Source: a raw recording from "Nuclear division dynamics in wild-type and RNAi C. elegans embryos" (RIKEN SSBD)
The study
A collection of 3D time-lapse DIC recordings of early C. elegans embryos, either wild type or with one gene silenced by RNAi, made to measure nuclear division dynamics. The record also lists a second pal-1 RNAi embryo and several wild-type (N2) embryos.

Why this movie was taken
It is one recording of the collection, an embryo after RNAi of pal-1 (C38D4.6), which encodes a Caudal-type homeodomain transcription factor (general knowledge, not from the record). It was not chosen for what it shows and may be uneventful. Imaging is label-free DIC, so there is no fluorescent marker and contrast comes from refractive differences. The six panels are six focal planes of the same embryo, 3.5 µm apart, in reading order, so a nucleus can pass from one panel to the next. Scale 0.158 µm per pixel. There are 179 frames, 40 s apart, from 0 to 118.7 min; time since fertilisation is not recorded. Anterior is not marked. Each frame was shrunk and divided by its median brightness, so overall brightness changes are not meaningful. 29 frames are missing and appear black; they are not biological events. How effective the RNAi was is not stated.

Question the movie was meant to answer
When and where do nuclei divide in this embryo, and does their timing or arrangement differ from wild type?

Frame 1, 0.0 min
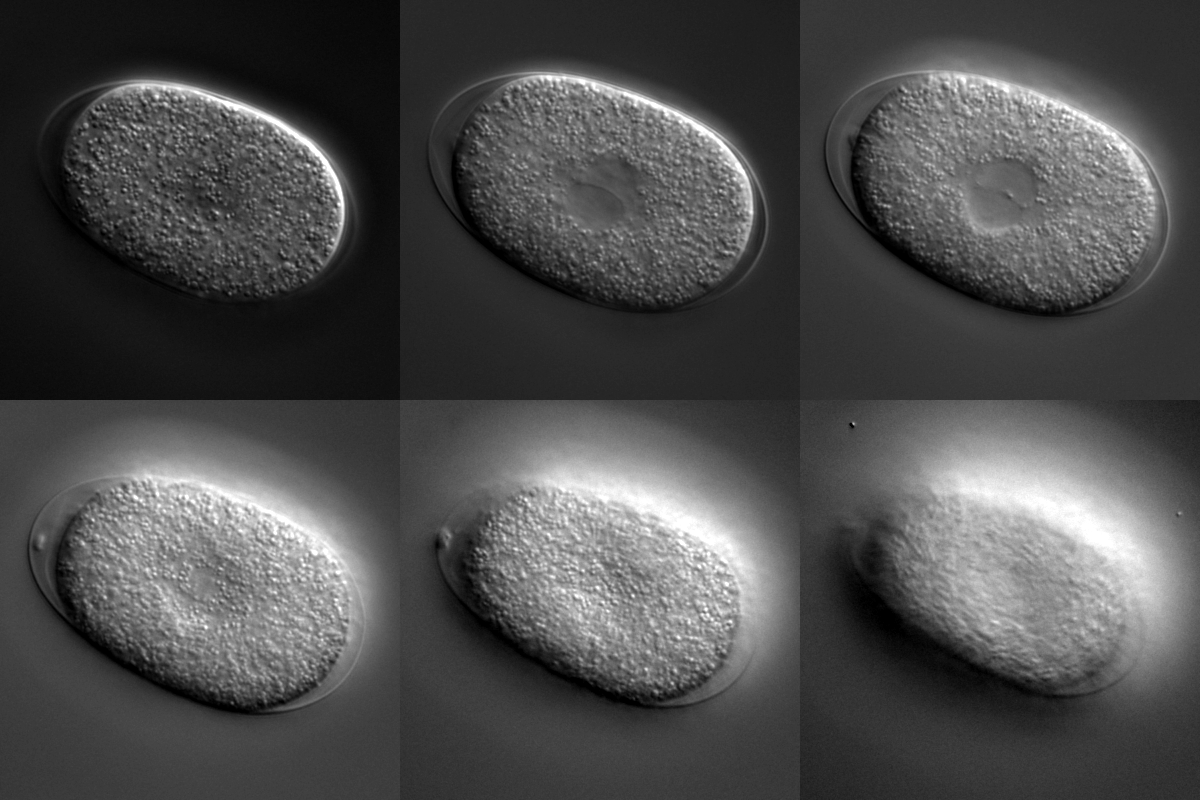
The embryo is still a single cell, the zygote P0, with its two pronuclei apparently joined near the centre shortly before the first mitosis. In the second and third planes they form a smooth area free of granules, crossed by a thin seam that is probably their apposed envelopes. The seam runs roughly along the long axis. Because centrosomes normally sit at the ends of this junction, the pronuclear pair has probably centred and rotated, ready to build a lengthwise spindle. The still-distinct outline suggests late prophase.

Yolk and lipid granules fill the cytoplasm, and their refractive contrast reveals nuclei and asters as clearings. The eggshell encloses the cell, leaving a gap at each end. A small body in one gap is probably a polar body, which would make that end anterior, though this is tentative.

In wild type, PAR polarity displaces the first spindle posteriorly, giving a larger AB and a smaller P1; AB divides first, and lineage-specific cell-cycle lengths follow. Maternal pal-1 mRNA is translated posteriorly from about the four-cell stage, and PAL-1 specifies C and D fates. If RNAi works, the earliest divisions should therefore look normal, with any deviation more likely later, in posterior lineages.

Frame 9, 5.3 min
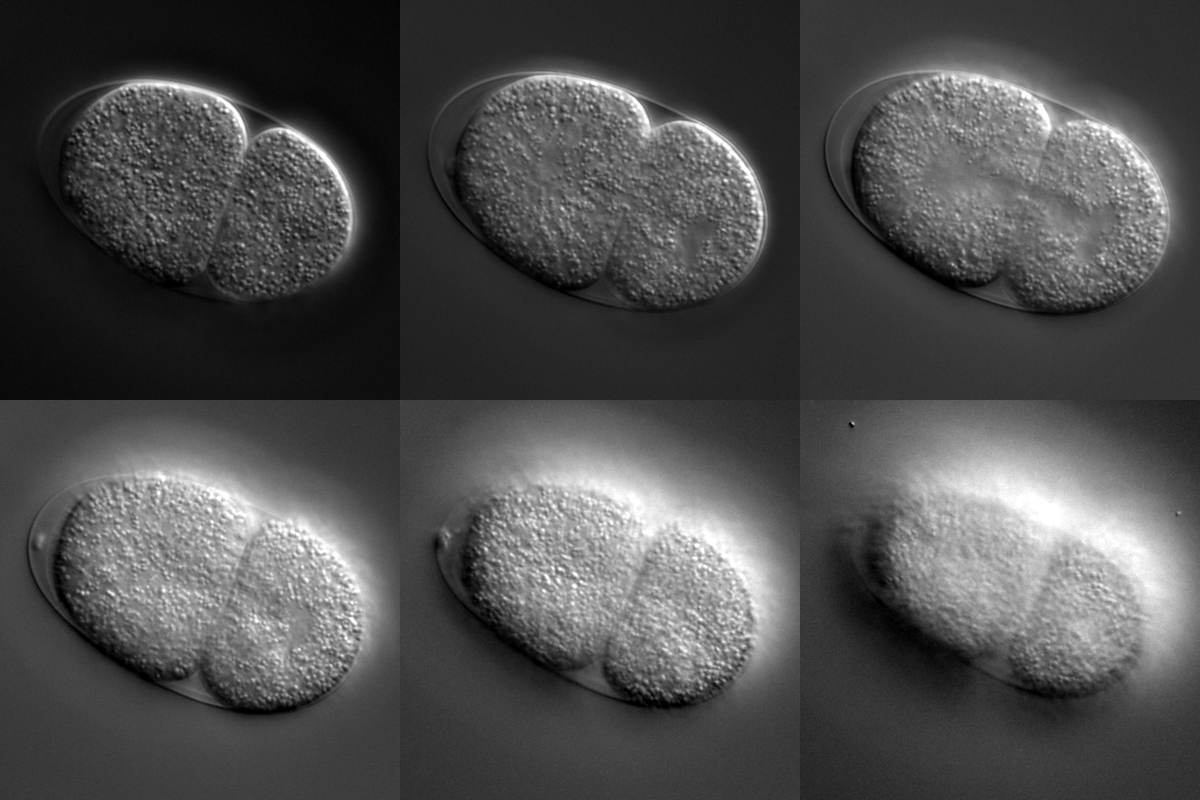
P0 has divided unequally and is finishing cytokinesis. By 2.0 min the pronuclear outlines were gone, leaving an elongated clear zone along the long axis, as expected once the envelopes break down and the spindle forms. By 4.0 min the clear zones had separated and one furrow had already cut in deeply from a single side, so anaphase fell within the unseen gap before it. The opposite side indented only by 4.7 min; such one-sided ingression is common in wild-type zygotes. The cleavage ring is now closing around the spindle midzone: membrane separates the daughters in the first plane and the last three, while granule-poor cytoplasm still bridges them in the third.

The larger daughter, AB, lies at the end with the probable polar body, strengthening the anterior assignment; the smaller is P1. In wild type, PAR-dependent cortical force generators pull harder on the posterior aster, and the furrow follows the displaced spindle. The clearing in P1 is spread across the cell axis, consistent with the posterior centrosome flattening under such pulling. No re-formed nuclei are distinct yet. This division looks normal, as expected before PAL-1 acts.

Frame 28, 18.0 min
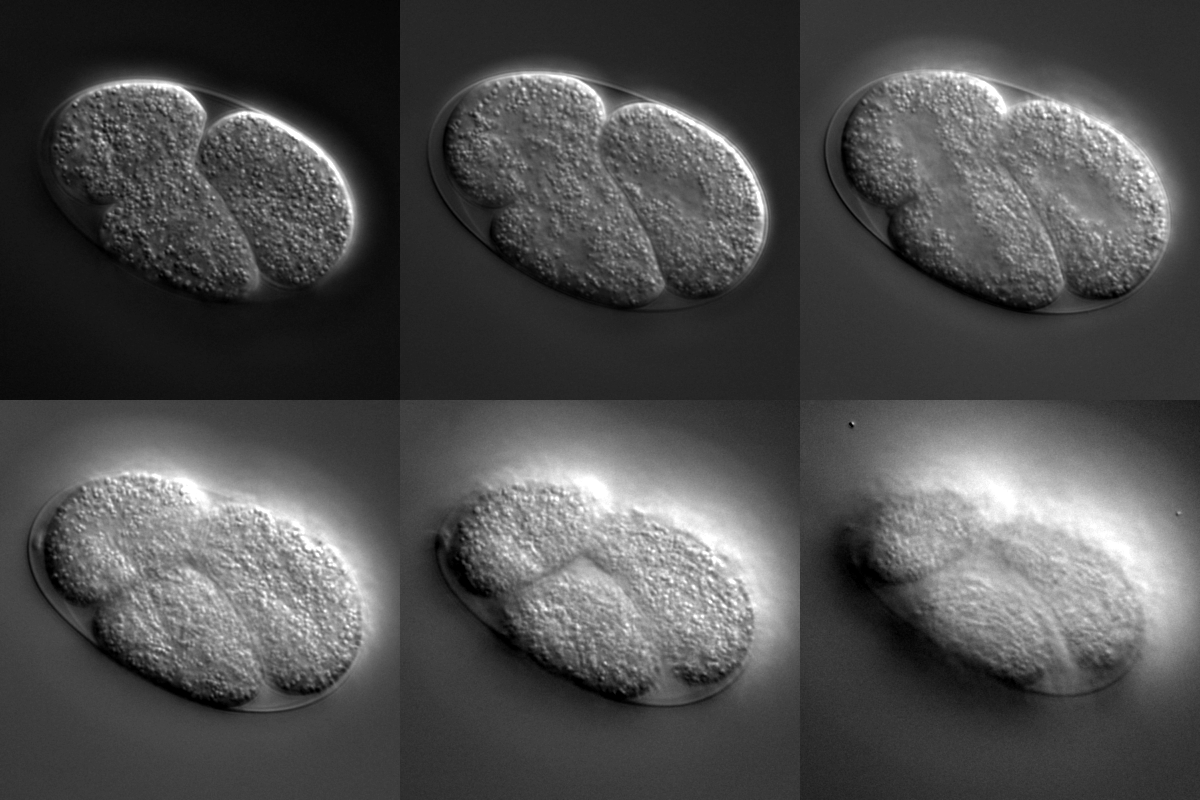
AB is dividing ahead of P1. Both nuclei re-formed near the new boundary by 7.3 min, then swelled and moved inward through 12-14 min as import rebuilt them and astral forces probably centred them. AB's nucleus shrank at 15.3 min and was gone by 16.7 min, while P1's was still intact, so AB leads already at envelope breakdown. AB has now passed anaphase and its furrow is closing unevenly: membrane separates the daughters in the last three planes, while cytoplasm still joins them in the first three. P1 has no furrow but contains a clear zone stretched lengthwise, probably its spindle after the centrosome pair rotated.

In wild type AB also leads by about two minutes, partly because it inherits more PLK-1, which promotes mitotic entry, and because the replication checkpoint is more active in P1 (PMC7859328).

Confined by the eggshell, AB's daughters are skewing. The one wedging alongside P1 is probably ABp, marking the future dorsal side; the other would be ABa. This still resembles wild type, so no pal-1 effect is evident.

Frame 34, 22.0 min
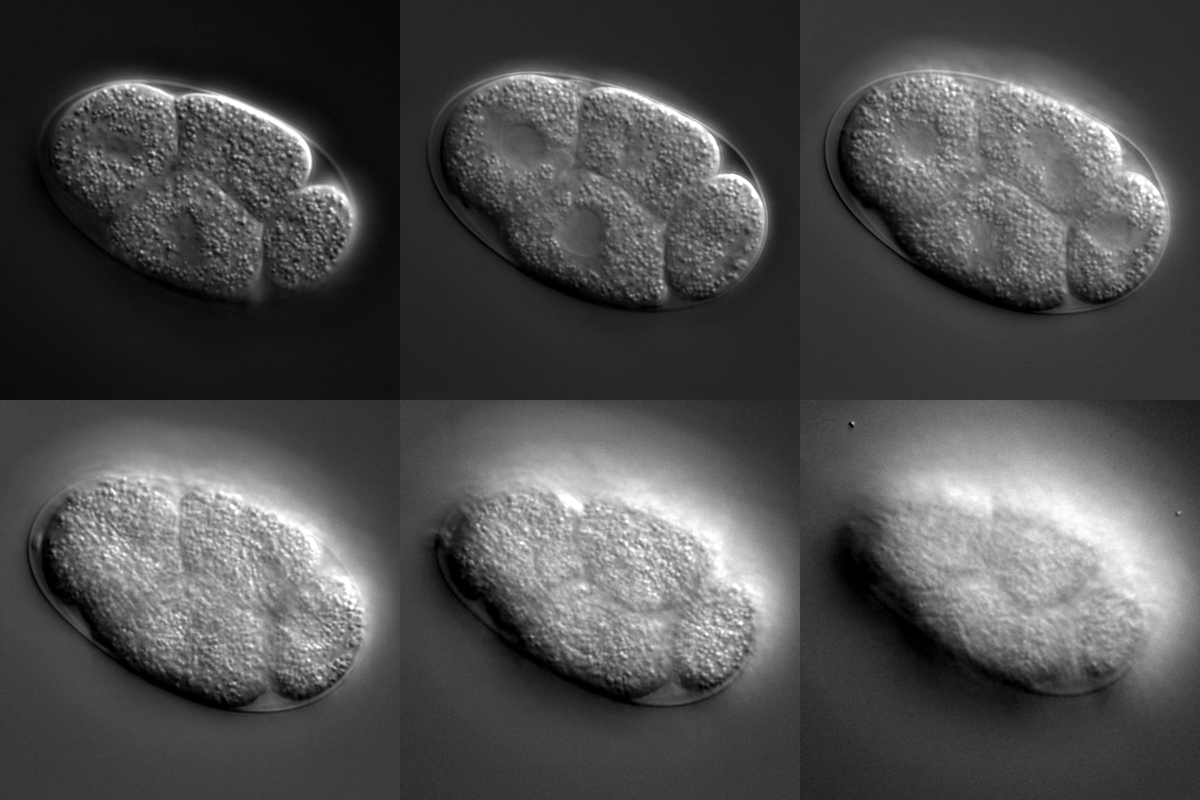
P1 has now divided, completing the four-cell stage. At 19.3 min it was still undivided, with a lengthened, granule-poor spindle region; by 20.7 min membrane separated a larger EMS from a smaller posterior P2. Anaphase and most furrowing therefore fell within about 80 s, roughly two minutes behind AB, close to the wild-type lag. The unequal split fits a second PAR-polarised, posteriorly displaced spindle.

ABa and ABp are already in interphase: their nuclei reappeared beside the new boundary and are now rounded clearings in the second plane. Those of EMS and P2, mainly in the third plane, are less sharply outlined, as expected of younger nuclei.

The cell called ABp touches P2 while ABa does not, strengthening that assignment and placing EMS ventrally. In wild type, this contact lets P2's APX-1 activate GLP-1/Notch in ABp, while P2 also polarises EMS through Wnt. PAL-1 normally begins to accumulate in EMS and P2 at this stage, so unaltered geometry and timing do not test the knockdown.

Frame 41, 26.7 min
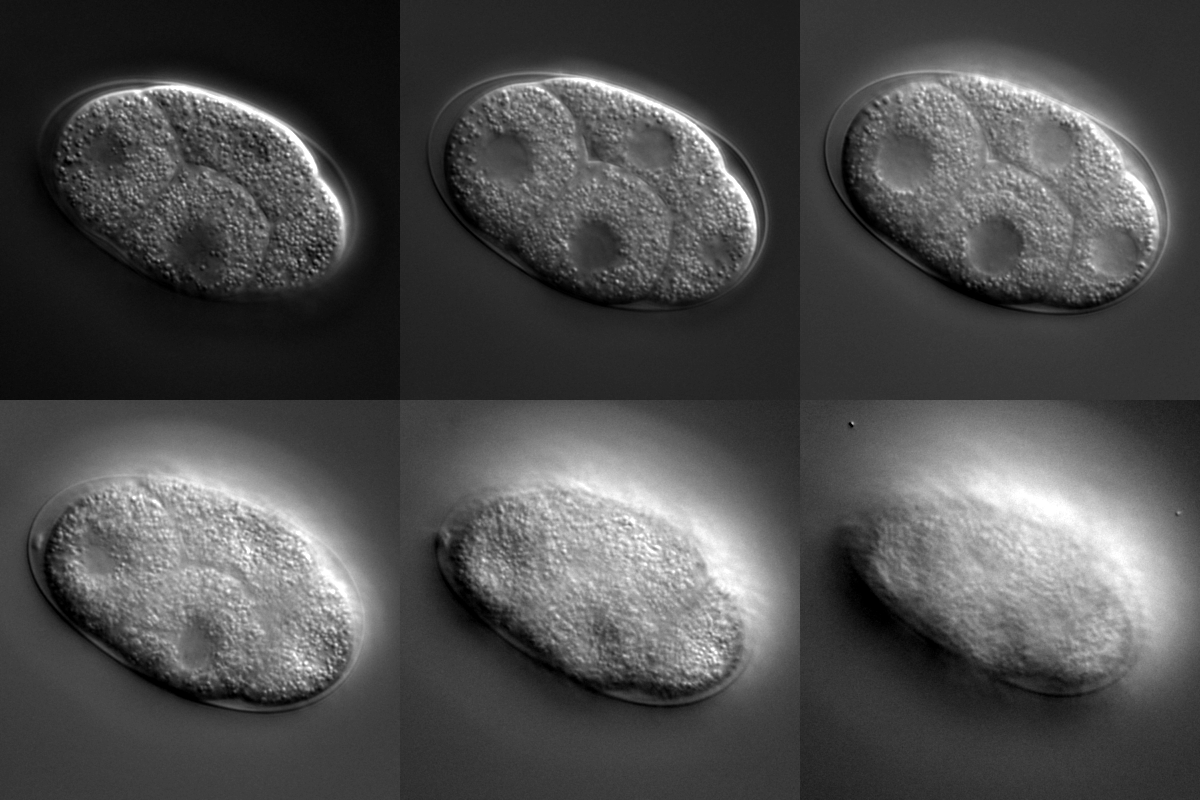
All four cells are now in interphase and none has divided. Their nuclei have enlarged as import refills them, and ABa and ABp have the largest: each shows as a smooth, sharp-edged clearing through several planes. The EMS and P2 nuclei, faint at first, are now rounded and distinct but smaller, consistent with their later birth and probably with smaller cell size. Both AB nuclear outlines persist, so these cells have not reached envelope breakdown.

The cells also pack more tightly. The deep clefts around P2 remained through 24.0 min but had largely flattened by 25.3 min, as P2 spread against its neighbours. Relaxing post-mitotic cortical tension and expanding adhesive contacts, in which HMR-1/E-cadherin takes part in wild type, probably drive this. ABa and ABp now bulge into EMS, suggesting that their cortices are tenser or EMS is softer. P2 still touches ABp and EMS, so the Notch and Wnt signalling contacts remain available. Nothing here indicates a pal-1 effect.

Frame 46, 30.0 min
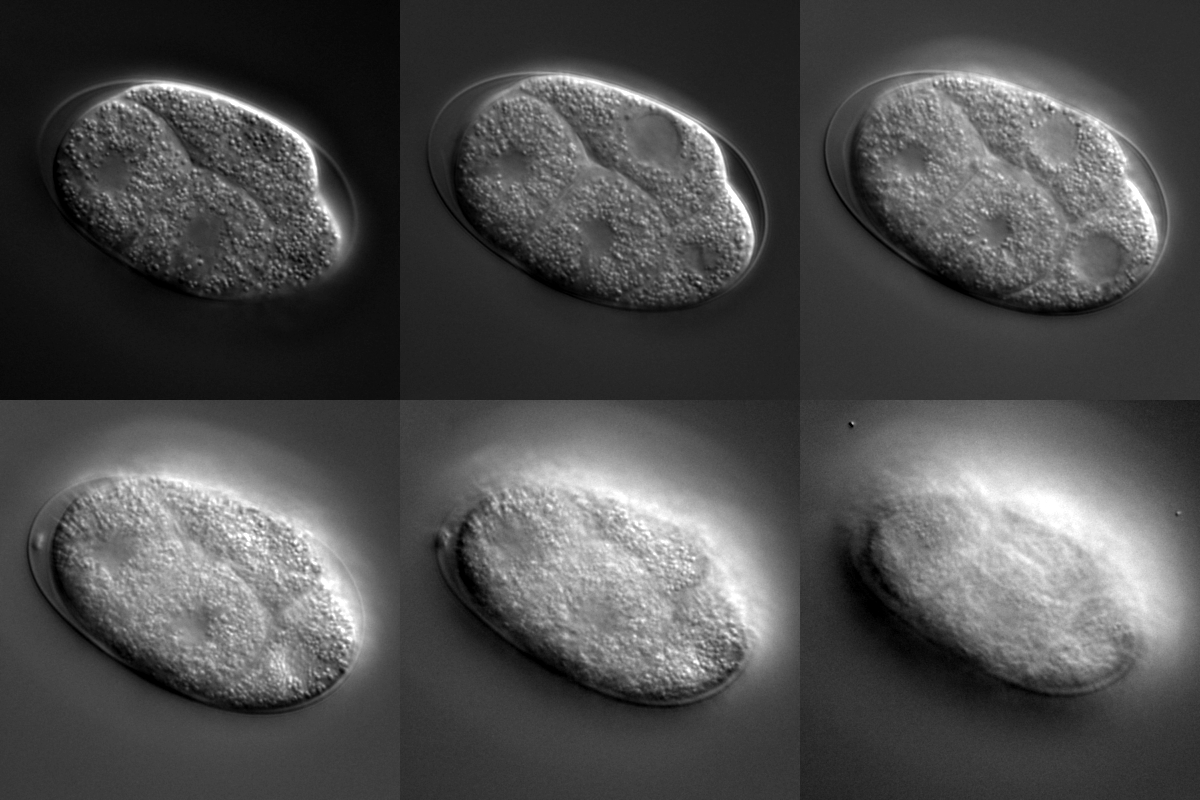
ABa and ABp are entering mitosis almost together, while EMS and P2 remain in interphase or prophase. The AB nuclear outlines soften from about 28.0 min and by 29.3 min have given way to smaller, diffuse clearings, so envelope breakdown probably falls in that window. Neither cell has a furrow yet.

Each AB cell now has granule-poor areas spread through several planes, with only a compact clearing in the third. This suggests a spindle lying roughly along the viewing axis and seen end-on, with yolk excluded around its poles. In wild type both AB spindles start nearly left-right, which would fit this view if left-right runs through the focal planes; the axis here is still an inference.

The EMS nucleus has grown and stays sharp-edged, as does P2's, preserving the wild-type order. ABa has drawn back slightly from the anterior eggshell, perhaps through mitotic cortical tension. AB timing says little about PAL-1, which normally accumulates in the EMS and P2 lineages.

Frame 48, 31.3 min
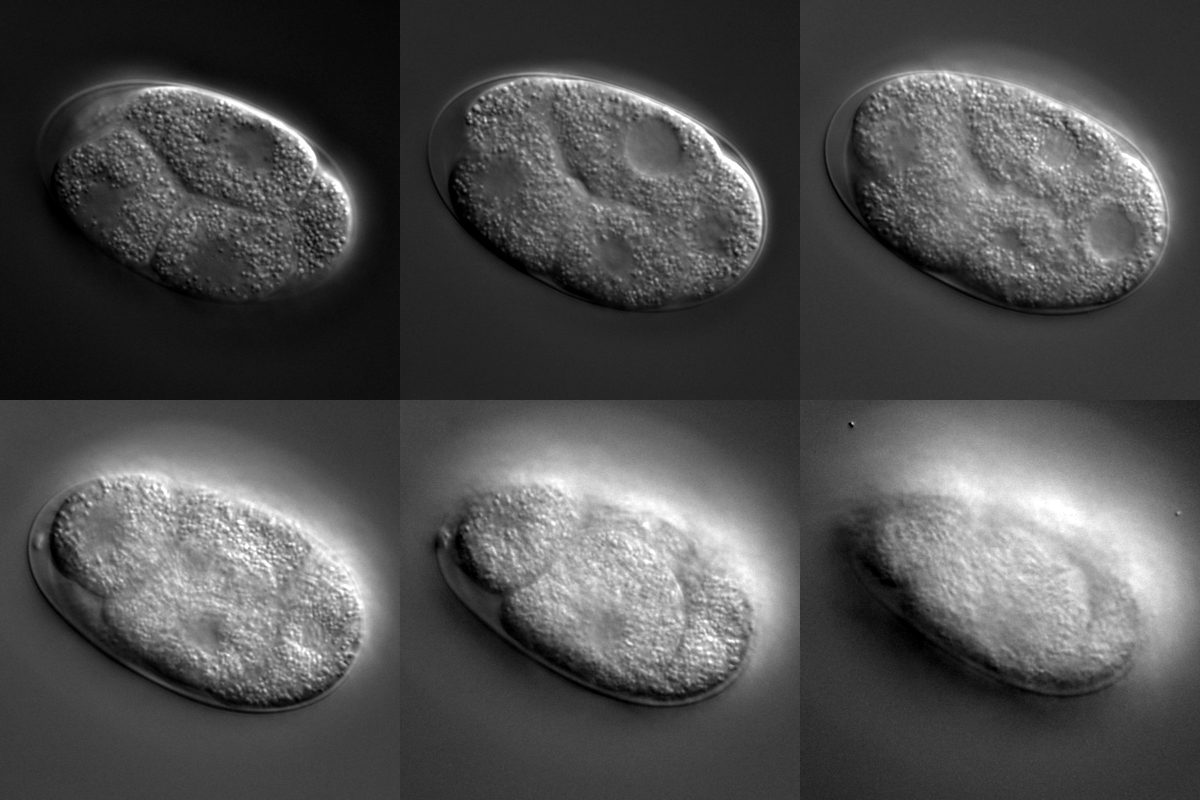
ABa and ABp appear to be in anaphase, and their dividing halves are swinging out of register under the eggshell. At 30.0 min each cell had much the same outline through the stack. By 31.3 min ABa lies dorsally in the first plane but as a rounded lobe further ventrally in the fourth and fifth, where ABp pushes forward beneath it. Clearings persist on both sides of the third plane, supporting spindles nearly along the viewing axis. Furrow closure is not resolved, because such a furrow would lie almost parallel to the focal planes.

In wild type, chiral actomyosin flows skew these spindles and move ABpl ahead of ABpr, establishing left-right asymmetry. The forward-shifted halves would then be on the left, in the deeper planes. That handedness looks normal if the first plane is nearest the viewer, which is not stated.

The EMS and P2 nuclei keep sharp outlines, so neither has broken down its envelope. Nothing points to a pal-1 effect.

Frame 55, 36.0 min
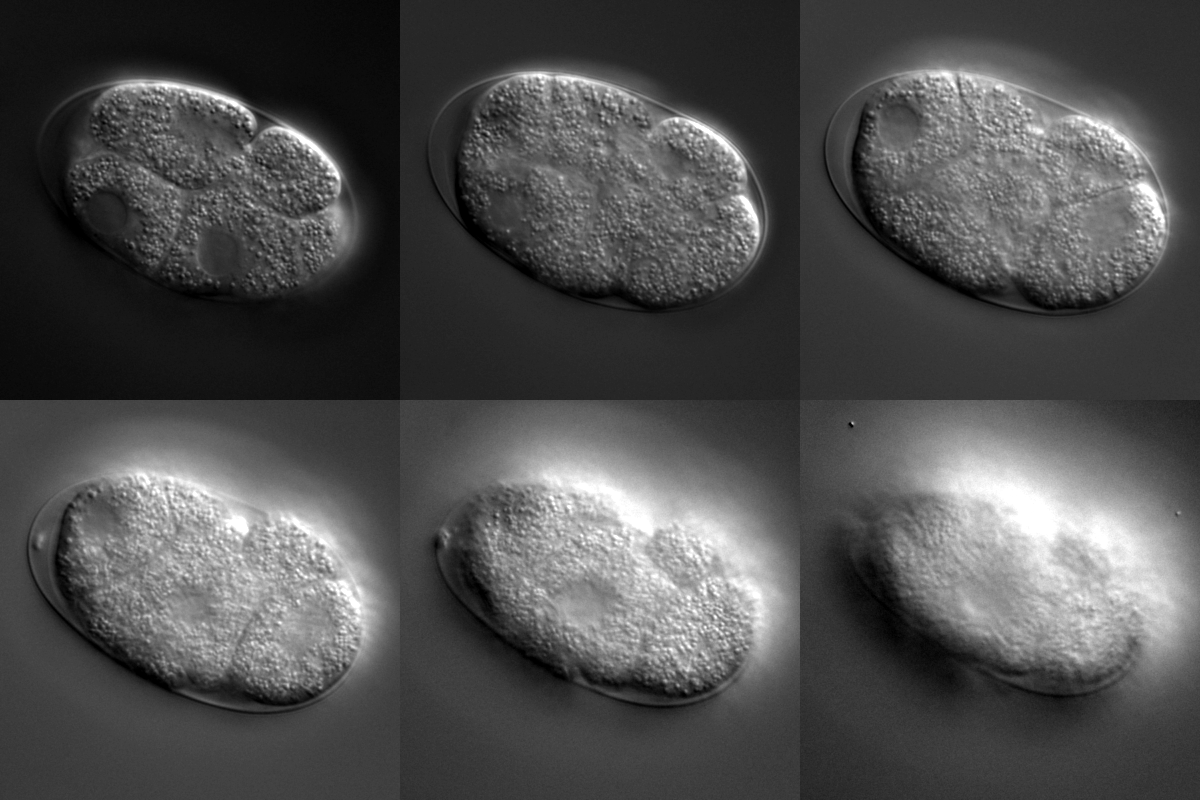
EMS has divided along the anterior-posterior axis, giving MS and E and making seven cells, with P2 still undivided. The EMS nucleus is outlined through 32.0 min and then fades into granule-poor cytoplasm, so its envelope probably broke down near 32.7 min. EMS is still one cell at 34.0 min, with an elongated clear zone, and by 35.3 min a deep cleft separates the daughters, so furrowing took little more than a minute, about three minutes behind AB. MS now reaches forward across ABal in the first plane. In wild type, Wnt and SRC-1 signals from P2 align this spindle and direct E toward endoderm; the orientation fits, but fate cannot be seen.

The four AB granddaughters are in interphase. Sharp nuclei mark ABar and ABpr in the first plane, ABal in the third and ABpl in the fifth, confirming the left-right divisions.

P2's nuclear clearing is larger and softer-edged, perhaps approaching mitosis or shifting through focus. The division order looks normal; P2's daughter C will better test PAL-1 loss.

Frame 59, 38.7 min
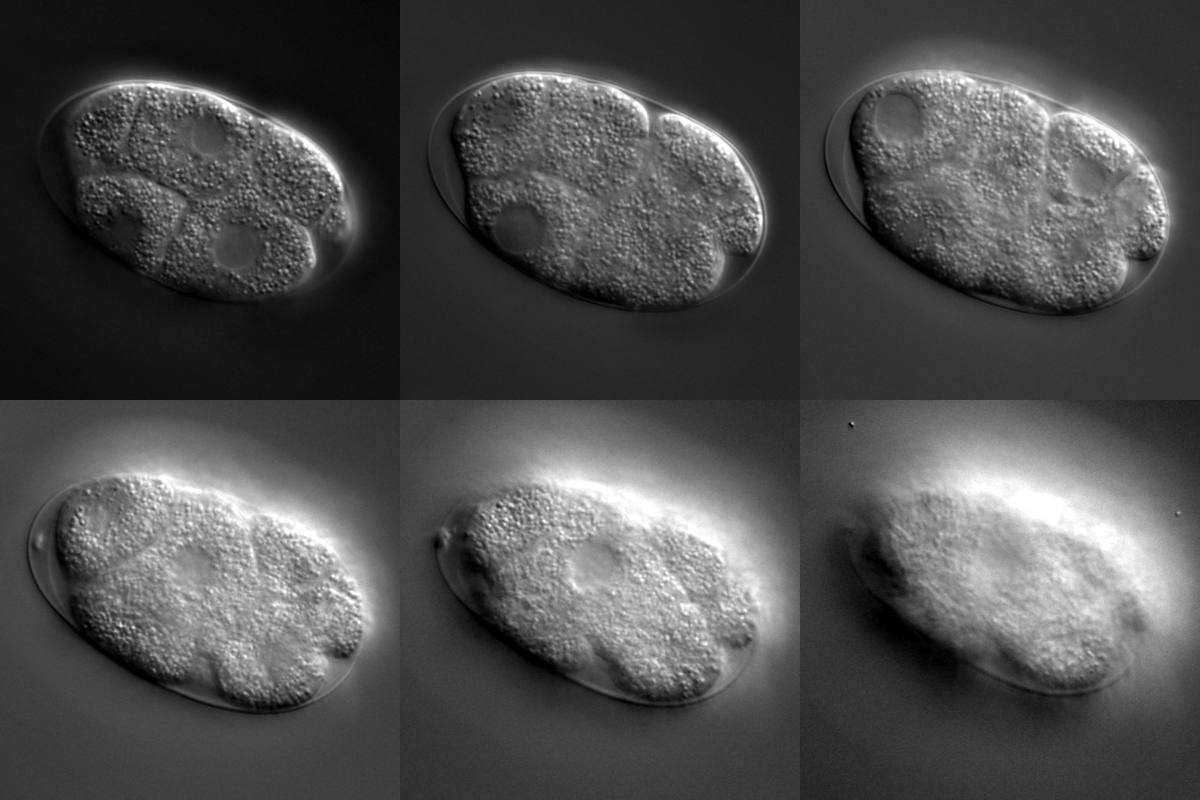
P2 is completing its unequal division, bringing the embryo to about eight cells. Its clear zone is still undivided at 36.7 min and an indentation shows at the posterior end by 38.0 min; by 38.7 min a deep cleft separates a large dorsal cell, probably C, from a small posterior cell against E, probably P3. Anaphase and furrowing thus fell within about two minutes, roughly four behind EMS. Full closure is not resolved. In wild type P2 reverses its polarity, partly through MES-1/SRC-1 signalling with EMS, so P3 forms beside E; this arrangement fits.

MS and E have rebuilt their nuclei, now sharp in the first and third planes, while their cleft is flattening as they spread together. ABpl's nucleus drifts ventrally and ABar's sinks to the second plane, probably as neighbours rearrange.

C's birth precedes its PAL-1-dependent fate, so this normal-looking division does not test the knockdown; C's later divisions may.

